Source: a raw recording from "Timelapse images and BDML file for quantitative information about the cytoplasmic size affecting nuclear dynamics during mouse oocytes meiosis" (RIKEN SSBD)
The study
Live mouse oocytes with normal, experimentally halved or experimentally doubled cytoplasm were followed through meiosis I by 3D confocal time-lapse, to test whether and how cytoplasm size matters for the acentrosomal spindle and chromosome alignment.

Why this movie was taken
It is one of several recordings of doubled-cytoplasm oocytes, collected for comparison with other cytoplasm sizes; it was not chosen for what it shows. Magenta is chromosomes (H2B-mCherry); green is microtubule-organising centres, MTOCs (mNeonGreen-Cep192). The label names are inferred from companion recordings. There is one panel, a 53 µm field around the chromosomes, smaller than the cell, at 0.133 µm per pixel. There are 78 frames; the interval is not recorded (3 or 5 min in other recordings of the study), nor is the time of nuclear envelope breakdown. Each frame is a maximum projection of 28 planes 1 µm apart, lightly smoothed, with fixed contrast per channel. The spindle is unlabelled and may be seen side-on, tilted or end-on. File names indicate top-hat filtering and registration, so cytoplasm and overall drift are not shown. Sudden dimming may be loss of focus.

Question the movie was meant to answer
In an oocyte with doubled cytoplasm, how do the MTOCs and the chromosomes change in arrangement over time during meiosis I, and how are they placed relative to each other?

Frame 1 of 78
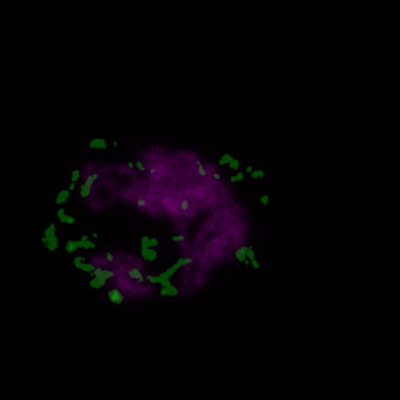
A mouse oocyte builds its meiosis I spindle without centrioles. Many MTOCs, marked here by Cep192, nucleate microtubules and are normally sorted into two poles, while kinetochore attachments bring the paired homologous chromosomes, marked by H2B, to the equator between them. This oocyte carries doubled cytoplasm, so the movie probes whether its MTOCs still gather into compact poles and its chromosomes still align when one chromosome set works in a much larger volume.

At this moment the system has no bipolar order. The MTOCs lie as some two dozen separate pieces scattered around the chromatin, tracing a rough shell about 30 µm across, close to the size of an oocyte nucleus. Some are compact; others are drawn into ribbons, including a branched one about 6 µm long. In other work, MTOCs are stretched along the nuclear envelope by dynein and then fragmented with help from KIF11, which would fit these shapes. The chromatin is still a diffuse cloud without distinct bivalents, curving around an unlabelled cavity that is probably the nucleolus or its remnant. The oocyte is therefore probably close to nuclear envelope breakdown, but the envelope is unlabelled, so I cannot say which side. MTOCs overlying chromatin may lie above or below it in this projection.

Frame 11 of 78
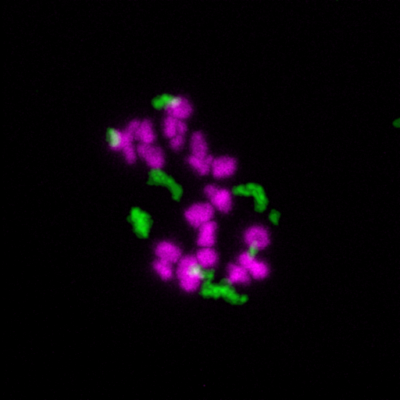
The oocyte has probably gone through nuclear envelope breakdown and entered early prometaphase. The MTOC shell shrinks from about 30 to 20 µm almost at once, as expected if the envelope collapses. Frame 1 was therefore probably just before or at breakdown, which settles the earlier doubt. The chromatin then condenses, H2B brightening as it draws into clumps and then into separate bodies, many probably single bivalents.

Meanwhile the MTOCs merge from some two dozen pieces into fewer than ten larger ones, probably gathered by motors on newly nucleated microtubules. They remain on several sides of the chromosomes, so no two poles are evident yet.

After the initial contraction, the chromosomes spread into a loose, broken chain about 26 µm long, with some beside MTOCs. Growing microtubules probably push them outward, though chromosome arms and kinetochores cannot be told apart here. One small MTOC recedes from the group, perhaps a cytoplasmic one not yet captured.

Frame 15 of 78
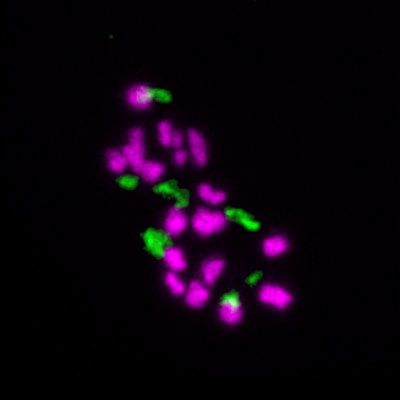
The oocyte is still in early prometaphase. It is driving its chromosomes apart while its MTOCs stay multipolar. The array of bivalents lengthens from about 26 to 34 µm, and most now lie as separate bodies. The spread is mainly outward at the ends: one bivalent pulls away from the rest with an MTOC alongside it, and two at the opposite end move outward and away from each other.

Several MTOCs now lie inward of nearby chromosomes. The MTOC that capped one flank slips to the inner side of its bivalents, and the one at the far end goes from outside to overlapping a bivalent on its inner side. This order supports growing microtubules pushing chromosome arms outward, probably from a central microtubule mass, though depth is lost here.

About seven MTOCs remain. One small piece probably joined the neighbouring ribbon, while the large terminal one split and then became a single visible piece, so clustering is slow and no poles are evident.

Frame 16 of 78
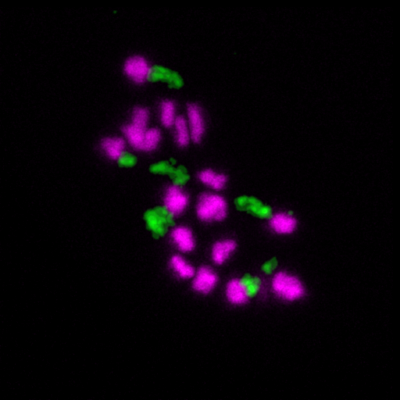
The oocyte keeps spreading its chromosomes while its MTOCs stay multipolar. The bivalent array lengthens again, from about 34 to 38 µm, mostly through outward movement at both ends, though tilt could contribute. Continued outward pushing by growing microtubules probably explains this. Three bivalents near one end now appear as separate, roughly parallel rods. One of them had looked like two bodies, probably the halves of one bivalent turning or stretching under microtubule force.

The MTOCs rearrange locally without merging: about seven remain. One ribbon leaves the edge of a central bivalent and now abuts an outlying one, while a terminal MTOC swings about 2 µm from the inner side of its bivalent to its flank. Microtubule motors probably move them, but contact in projection does not prove attachment. The inward placement noted earlier is therefore not stable or general, and the largest MTOC still sits on an outer flank, so it only weakly supports central pushing. No pole pair or equator is visible.

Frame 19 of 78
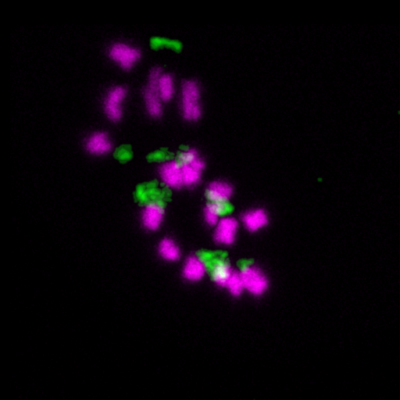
The oocyte remains multipolar, but part of its spindle may be gaining local bipolar order. The terminal MTOC ribbon separates from its neighbouring bivalent and moves away from two smaller MTOCs deeper in the array, widening their gap from about 12 to 15 µm. Between them, three or four elongated bivalents lie side by side, some up to 7 µm long and roughly parallel to that gap. Opposing microtubule pull probably stretches them, although the kinetochores are unlabelled.

Elsewhere, the ribbon that abutted an outlying bivalent withdraws and overlaps central bivalents, so that contact was transient. Two neighbouring bivalents draw together beside another MTOC, and the MTOC at the opposite end spreads over its bivalents.

The array stops lengthening, near 39 µm, but two bivalents emerge as if from beyond the imaged depth. Tilt may therefore hide further spread. About seven MTOCs remain, so no global pole pair has formed.

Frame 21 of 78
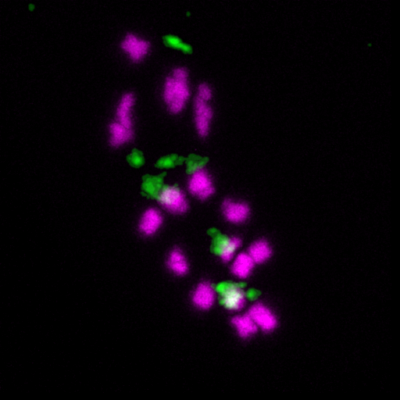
The oocyte is elongating its multipolar array again, and local bipolar order is strengthening at one end. The chromosome array lengthens from about 39 to 44 µm, so its earlier halt was only a pause. Most of the extension lies in the far half, where the MTOC group among the terminal bivalents moves from about 16 to 19 µm away from the central MTOCs. Sliding or growing microtubules probably drive this, although tilt could contribute.

In the other half, the MTOC gap stays near 15 µm. One flanking bivalent stretches to about 7 µm and looks narrowed partway along, consistent with opposing pull on paired homologues. On the opposite flank, an outlying bivalent moves inward, almost end to end with its neighbour.

The central MTOCs draw closer: the largest moves toward a row of three smaller ones facing the stretched bivalents. This may be a shared middle pole. The far bivalents remain compact and scattered around their MTOCs, so the chromosomes have no common equator.

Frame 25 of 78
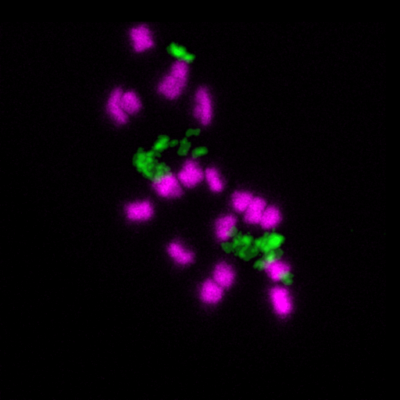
The oocyte is now consolidating its MTOCs into three groups rather than two poles. The largest central MTOC has joined its neighbour in the row, forming a curved cluster trailing a few small pieces. In the far half, the single MTOC slides past its bivalent and meets the terminal group, closing a gap of about 7 µm. Clustering motors on shared microtubules probably draw them together.

The array has stopped lengthening, at about 43 µm. The central and far groups stay 17–19 µm apart, so clustering is local and has not resolved the tripolar layout.

The local bipolar order described earlier has not strengthened. Between the terminal ribbon and the central cluster, one stretched bivalent shortens from about 7 to 5 µm, another bends and then appears as two adjacent bodies, and a third reaches the ribbon. Attachments are probably unstable, though tilt or separating overlapped bivalents could contribute. Bivalents surround the far cluster on several sides, and no common equator has formed.

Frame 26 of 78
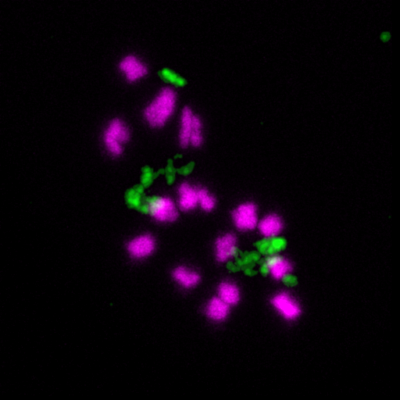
The oocyte keeps its three-pole layout, and most of what moves is local. The terminal MTOC ribbon stays about 15–17 µm from the central cluster, and the far group stays 18–19 µm beyond that, so no pair of groups is closing. The chromosome array shortens slightly, to about 41–42 µm, which tilt alone could explain.

In the central group, the trailing MTOC pieces now form an almost continuous chain with the main cluster. One arm of that cluster reaches over a neighbouring bivalent. Clustering motors probably link the pieces, but the group forms a curved band rather than a compact pole.

Between the ribbon and this band, the bivalent that looked like two bodies again reads as one, while its neighbour now shows two parallel rods about 5–6 µm long. Bivalents are probably turning about unstable attachments, though overlapping bivalents could look the same. The isolated MTOC far from the array probably lay outside the imaged region before.

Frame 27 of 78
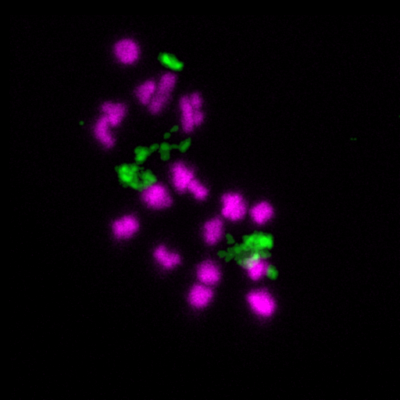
The oocyte keeps its three MTOC groups but tightens two of them internally. In the far group, the large bright MTOC joins the lacy pieces beside it, leaving one small satellite. The bivalent that had abutted this MTOC now sits clear of it, so their contact was probably loose. In the central group, the arm that reached over a bivalent draws back into a rounder, hollow-looking cluster next to it, while the side chain stays stretched out. Motors that crosslink microtubules probably cause this gathering.

The groups themselves come no closer, at about 16 and 18–19 µm apart. The chromosome array stays near 42 µm, and most of the shared movement is a slight swing of the whole assembly.

Between ribbon and centre, the broad chromatin body again resolves into two, one elongated to about 6 µm. This repeated switching favours two overlapping bivalents, weakening my earlier reading of one bivalent bending or turning. A bivalent on the flank opens into two lobes, probably by turning or stretching. No common equator is visible.

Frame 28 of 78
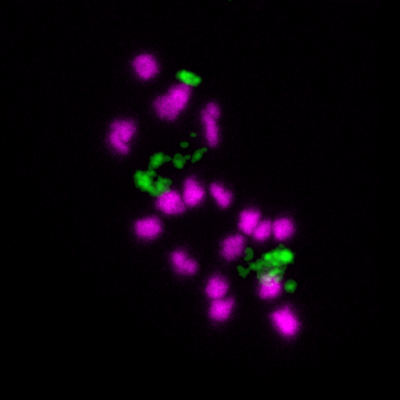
The oocyte stays tripolar, and the tightening I described within two MTOC groups has not held, so clustering remains slow and reversible. The central cluster opens from a hollow ring into a C shape, with its side chain still strung out. In the far group, two inner pieces stand a little more apart, and the satellite remains separate. The central cluster sits about 1 µm closer to the ribbon, a shift too small to count as poles merging. The array stays near 42 µm, most structures moving together.

The bivalents move more than the poles. Beside the far group, an additional body appears between two bivalents, probably one previously hidden by overlap. Two central bivalents part, and in a neighbouring pair one swings toward the far MTOCs. The two-lobed flank body shortens from about 7 to 5 µm, while the paired rods now look like one. Weak, changing attachments probably let bivalents turn, although overlap could contribute. No common equator forms.

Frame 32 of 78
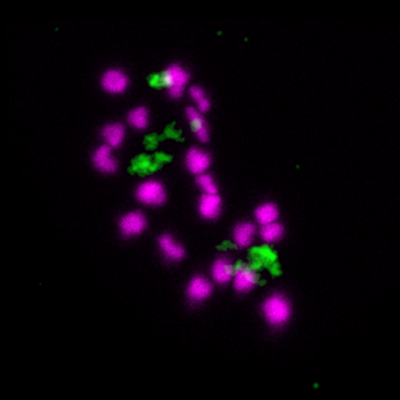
The oocyte may be starting to resolve its three-pole layout. The gap between terminal MTOC ribbon and central cluster narrows steadily from about 15 to 11 µm, while the far group stays roughly 18–20 µm from the centre. Clustering motors could draw these two together, though tilt could foreshorten the gap.

Within groups, sorting continues: the side chain condenses into two clumps and the far satellite joins its cluster, but one small inner piece comes loose. A chain fragment now overlies a rod-shaped bivalent.

One bivalent leaves the far MTOCs and joins two others end to end, extending a file along one flank of the central MTOCs. Lateral microtubule transport could carry it, but no shared equator forms.

About 20 chromatin bodies now resolve, matching the mouse oocyte's 20 bivalents. The two-lobed flank body and the long rod each separate into two, so some apparent stretching was probably neighbouring bivalents, weakening my earlier case for bipolar tension.

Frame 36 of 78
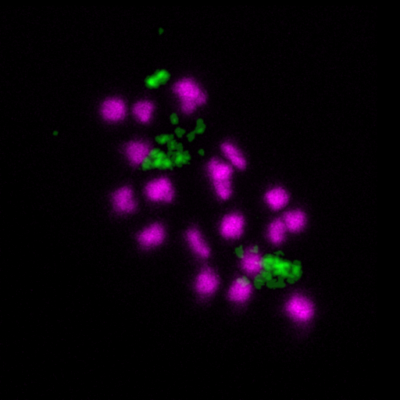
The oocyte keeps its three MTOC groups, but its bivalents may be starting to gather between the two larger ones. On both flanks of the central cluster, bivalents move 4–5 µm toward the far group, including the rod and one opposite it; near the far group, a few shift 1.5–3 µm inward. Changing attachments and lateral sliding along microtubules probably move them, although some rotation or tilt could contribute. The end-to-end file breaks apart, and several bivalents remain beside the ribbon, so there is still no equator.

The poles have not resolved. The ribbon-to-centre gap hovers near 11 µm, so the closing I described has stalled, and the far group lies about 19–21 µm from the centre. One side clump merges into the central cluster, but other pieces fragment, leaving it lacy and broad. The ribbon clears its overlapping bivalent, and the chain fragment leaves the rod, suggesting those contacts were loose or only projected overlap.

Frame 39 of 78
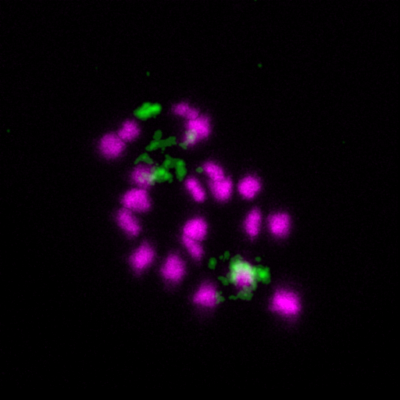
The oocyte keeps its three MTOC groups while its whole assembly foreshortens or compacts, most sharply in the middle of this interval. The chromosome array shortens from about 41 to 36 µm. The ribbon-to-centre gap falls from about 10 to 8 µm and the centre-to-far gap from about 21 to 17–18 µm. Such proportionate shrinkage favours the spindle tilting in depth over selective merging of two groups, though inward pulling by clustering motors could contribute.

Within groups, the MTOCs loosen rather than tighten. The central cluster opens into strands, one fragment now overlying a bivalent near the ribbon, while the far cluster overlaps a bivalent that had sat beside it, with satellites spread around both. The ribbon alone stays compact.

About 20 bivalents resolve, but they line both flanks of the array instead of forming an equator. One moves about 3 µm away from the axis beneath the central cluster, joining a file along one flank. The gathering between the larger groups that I suggested earlier has therefore not produced alignment.

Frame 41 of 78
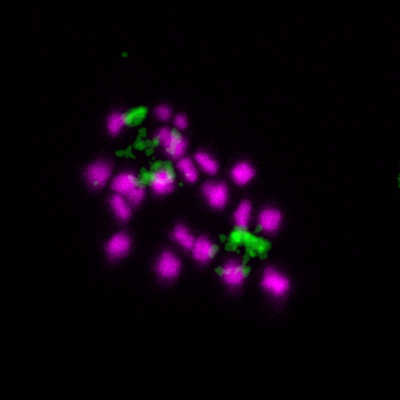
The oocyte still has three MTOC groups, but the MTOCs of its far group gather. The scattered pieces become a bright band about 6 µm long, with a few satellites, and clear the bivalent they had overlapped. The centre-to-far gap falls from about 18 to 15–16 µm, almost entirely in the last frame, while the ribbon-to-centre gap stays near 8 µm and the array shortens only slightly. A change this sudden could be the far end dipping in depth, so clustering motors are only a possible contributor and the groups cannot yet be said to be merging.

The bivalents remain mobile. One body from the middle of the array appears to travel about 8 µm into overlap with the central MTOCs. If I have followed the same bivalent, this may be lateral, dynein-driven transport toward a pole. Beside the ribbon, a touching pair separates: one bivalent moves against the ribbon, the other about 4 µm toward the central group's flank. The outermost bivalents still lie beyond the far MTOCs, so no equator has formed.

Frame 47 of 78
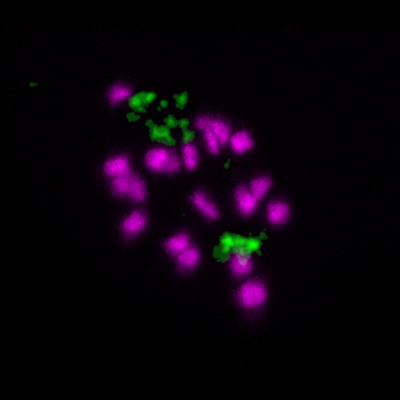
The oocyte is now moving from three MTOC groups toward two. The ribbon-to-centre gap closes gradually from about 8 to 5 µm, leaving a loose group with several separate pieces. The centre-to-far gap fluctuates and ends wider, near 18 µm rather than 15–16. Tilt alone should change both gaps in the same direction, so selective merging by clustering motors is now likelier.

The nascent poles differ: the far group takes in most satellites and stays a tight band, while the other remains fragmented. Late in the interval, the central MTOCs clear the bivalent they had overlapped and end on its outer side, weakening my suggestion that it was transported to a pole.

Most of the 20 resolved bivalents now lie between or flanking the two groups. Two that sat beside the ribbon shift inward, probably through changing attachments. One bivalent remains outside the loose pole and two beyond the far band, and the rest are spread along the axis, so bipolarity is emerging without an equatorial plate.

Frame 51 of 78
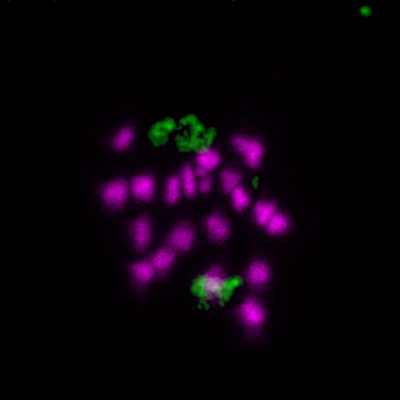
The oocyte is consolidating its bipolar layout, and some bivalents now begin to line up across the pole axis. In the fragmented pole, most scattered pieces gather into two neighbouring clumps, about 4–5 µm apart and side by side across the axis, so this pole is broad but more coherent. Clustering motors probably continue to draw it together, although one small MTOC stays uncaptured among flank bivalents. The gap to the far pole rises from about 19–20 to 24–25 µm, then falls back to about 21, so no lasting elongation is established.

About ten bivalents form a curved row across the axis. Several narrow ones lie parallel to it, consistent with bi-orientation, though kinetochores are unseen. The row sits nearer the broad pole, with others scattered behind it, so it is not yet a metaphase plate.

The far MTOCs slip past one bivalent, leaving it on their flank, but now overlap another. One bivalent still lies beyond them, so alignment lags behind pole sorting.

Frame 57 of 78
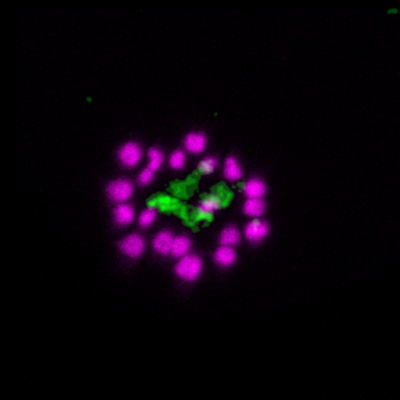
The oocyte's bipolar assembly is probably turning until we look almost down its pole axis. The projected gap between the two MTOC groups falls from about 21 to 5 µm, with one small rebound, yet the groups stay recognisable, one a bright band and the other a pair of lobes. The bivalents do not close in with them: the array shortens from about 27 to 20 µm but stays over 20 µm wide, and many elongated bivalents now look round, as if seen end-on. True collapse toward one pole could also surround MTOCs with chromosomes, so rotation is favoured but unproven without depth.

From this view, 19 of the 20 resolved bivalents form a hollow ring around the MTOCs, with one overlying them. This resembles the prometaphase belt of normal mouse oocytes, where chromosomes move along the spindle surface to the rim of the future equator [PMC12457643]. Their spread along the axis is now hidden, so the ring does not establish an equator. One small MTOC remains over a flank bivalent, still uncaptured.

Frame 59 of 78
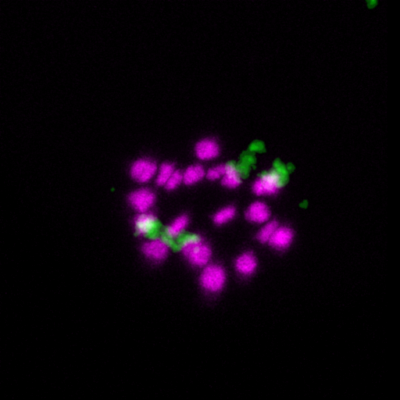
The oocyte's whole bipolar assembly tips out of its near end-on orientation, so its two poles separate in projection. The MTOC gap jumps from about 5 to 15 µm in one frame, then reaches about 16 µm, while the chromosome array stays roughly 20–22 µm across. The band and paired lobes keep their forms, and several bivalents again look elongated, roughly parallel to the pole axis. Such rapid, coordinated change fits rotation far better than spindle growth and weakens the collapse alternative I left open.

The view is still oblique, which limits what it says about alignment. If the spindle is as long as the 24–25 µm gap seen earlier, its axis lies only about 40° from the line of sight. Even a flat ring of bivalents would then spread about 13–14 µm along the projected axis and overlap both MTOC groups. The 17 µm actually spanned therefore suggests a belt several micrometres deep, not bivalents scattered from pole to pole. Some may be bi-oriented, though kinetochores are unseen. The lobed pole remains split, and a small MTOC now lies outside the flank bivalents, perhaps the uncaptured one.

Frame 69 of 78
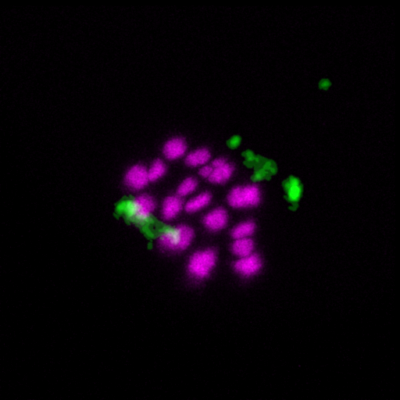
The oocyte now shows a clearly bipolar spindle, with its bivalents gathered between the poles. Partway through, the assembly turns nearly side-on, widening the projected MTOC gap from about 15 to 25 µm. Both MTOC groups then stand clear of the chromosomes, so the bivalent–MTOC overlap I described earlier was mostly projection.

In that view, bivalent centres span about 10–12 µm along the axis, against roughly 20 µm across. Many are elongated along it, as expected for bi-orientation. They form a thick belt, about 14 µm deep edge to edge, and not a tight metaphase plate. The assembly then tips sharply, cutting the gap to about 10 µm, before reopening to 18 µm with the band again overlying chromosomes. This reversibility supports whole-spindle rotation. A distant MTOC keeps about 29 µm from the chromosomes as the poles tip, so the spindle probably turns within the cytoplasm instead of rolling with the whole oocyte.

The poles stay broad, about 8–10 µm, one a band and the other in several pieces. A satellite meets this split pole while another small piece separates from it. The distant MTOC later ends about 8 µm closer, perhaps carried inward by dynein on microtubules. No homologue separation is visible.

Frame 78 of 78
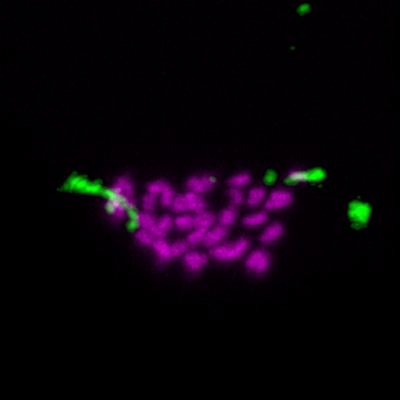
The oocyte has probably just entered anaphase I, from a bipolar spindle that never formed a tight metaphase plate. The spindle lies side-on again for most of this interval, with poles about 24–27 µm apart and bivalents in a belt about 15–16 µm deep edge to edge. The belt then loosens to about 19 µm as one small chromatin body moves out toward the split pole. In the final frame, the array stretches to at least 24 µm and resolves into well over 20 smaller, dimmer bodies, more than the 20 bivalents can supply, while total H2B signal hardly changes. Separase cleavage of arm cohesin would release homologues this way; rotation alone would not.

Some chromosomes already overlap MTOCs at both poles, while many remain between, with no clear gap. Homologues parting from so deep a belt could look like this at first, so one frame cannot show whether segregation is poorly coordinated. The pole gap widens from about 26 to 30 µm, perhaps spindle elongation. The band pole stays stretched, and the split pole fragments further, its brightest piece now about 8–9 µm away. The distant MTOC recedes by about 10 µm, so my inward capture was not sustained. The movie ends before segregation accuracy can be judged.

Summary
The oocyte builds its meiosis I spindle without centrioles: motors gather scattered MTOCs into poles, and microtubules capture and orient bivalents. Times are frame numbers; the whole movie spans about 3.9 or 6.4 h at 3 or 5 min per frame.

At frame 1, probably near nuclear envelope breakdown, some two dozen MTOC pieces surround diffuse chromatin. By frame 11 the MTOC shell has shrunk, chromosomes are condensing and fewer than ten larger MTOC pieces remain. The bivalents then spread to about 44 µm by frame 21. Three MTOC groups persist from about frame 25 to 41, with slow, reversible clustering. The ribbon and central groups draw together by frame 47, giving two poles. The spindle probably rotates between frames 51 and 69, revealing bivalents around it and then a thick belt between the poles. By frame 78 the array has stretched and split into well over 20 bodies, probably early anaphase I.

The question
The movie answers it partly. MTOCs go from a perinuclear shell (frame 1), through a multipolar stage with three groups (frames 25–41), to two broad, unequal poles (frames 47–51). Chromosomes first scatter along and around the MTOC groups, some lying beyond them (frames 21–47). They later gather between the poles in a belt about 14–16 µm deep edge to edge (side-on at frames 62–64 and 70–76), never a tight plate. Frames 62–64 show this first and clearly; frame 69 is tilted. Frame 78 shows chromosomes reaching both poles. Projection hides depth, and kinetochores and microtubules are unlabelled. Side-on plates in two other doubled oocytes and an electrofusion control, probably of normal volume, reached about 10–11 µm, so doubled cytoplasm does not always prevent a tighter plate, and this one oocyte cannot show that it caused the loose belt.

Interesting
1. The oocyte probably enters anaphase from a loose belt. In normal mouse oocytes the checkpoint already responds weakly to a few misaligned chromosomes [PMC3898714], and a low ratio of kinetochores to cell volume may weaken it further [PMC6416240]; either would fit. I am fairly confident of the belt and moderately of anaphase, since the movie ends there. Imaging Mad2 and kinetochores, with securin destruction, and counting chromosomes in the resulting eggs would test it.

2. The poles mature differently: the far group forms a coherent band, while the pole made from the ribbon and central groups stays fragmented. Merging alone does not explain this, because the far group also formed from two MTOC groups by frame 25. Another doubled oocyte likewise ends with one band and one fragmented pole. The asymmetry is clear, its cause unknown. Tracking MTOCs in 3D across many oocytes, then perturbing dynein or KIF11, could test it.

3. The bipolar spindle appears to tumble reversibly (frames 51–69). A distant MTOC keeps its place during one tip, so the spindle probably turns within the cytoplasm. The electrofusion control also swings from side-on to oblique, so a doubled cytoplasm is not needed; weak cortical or actin anchoring is one guess. I am fairly confident of rotation, not of its cause. Labelled microtubules and cortex in 3D, comparing cytoplasm sizes and actin disruption, could test this.

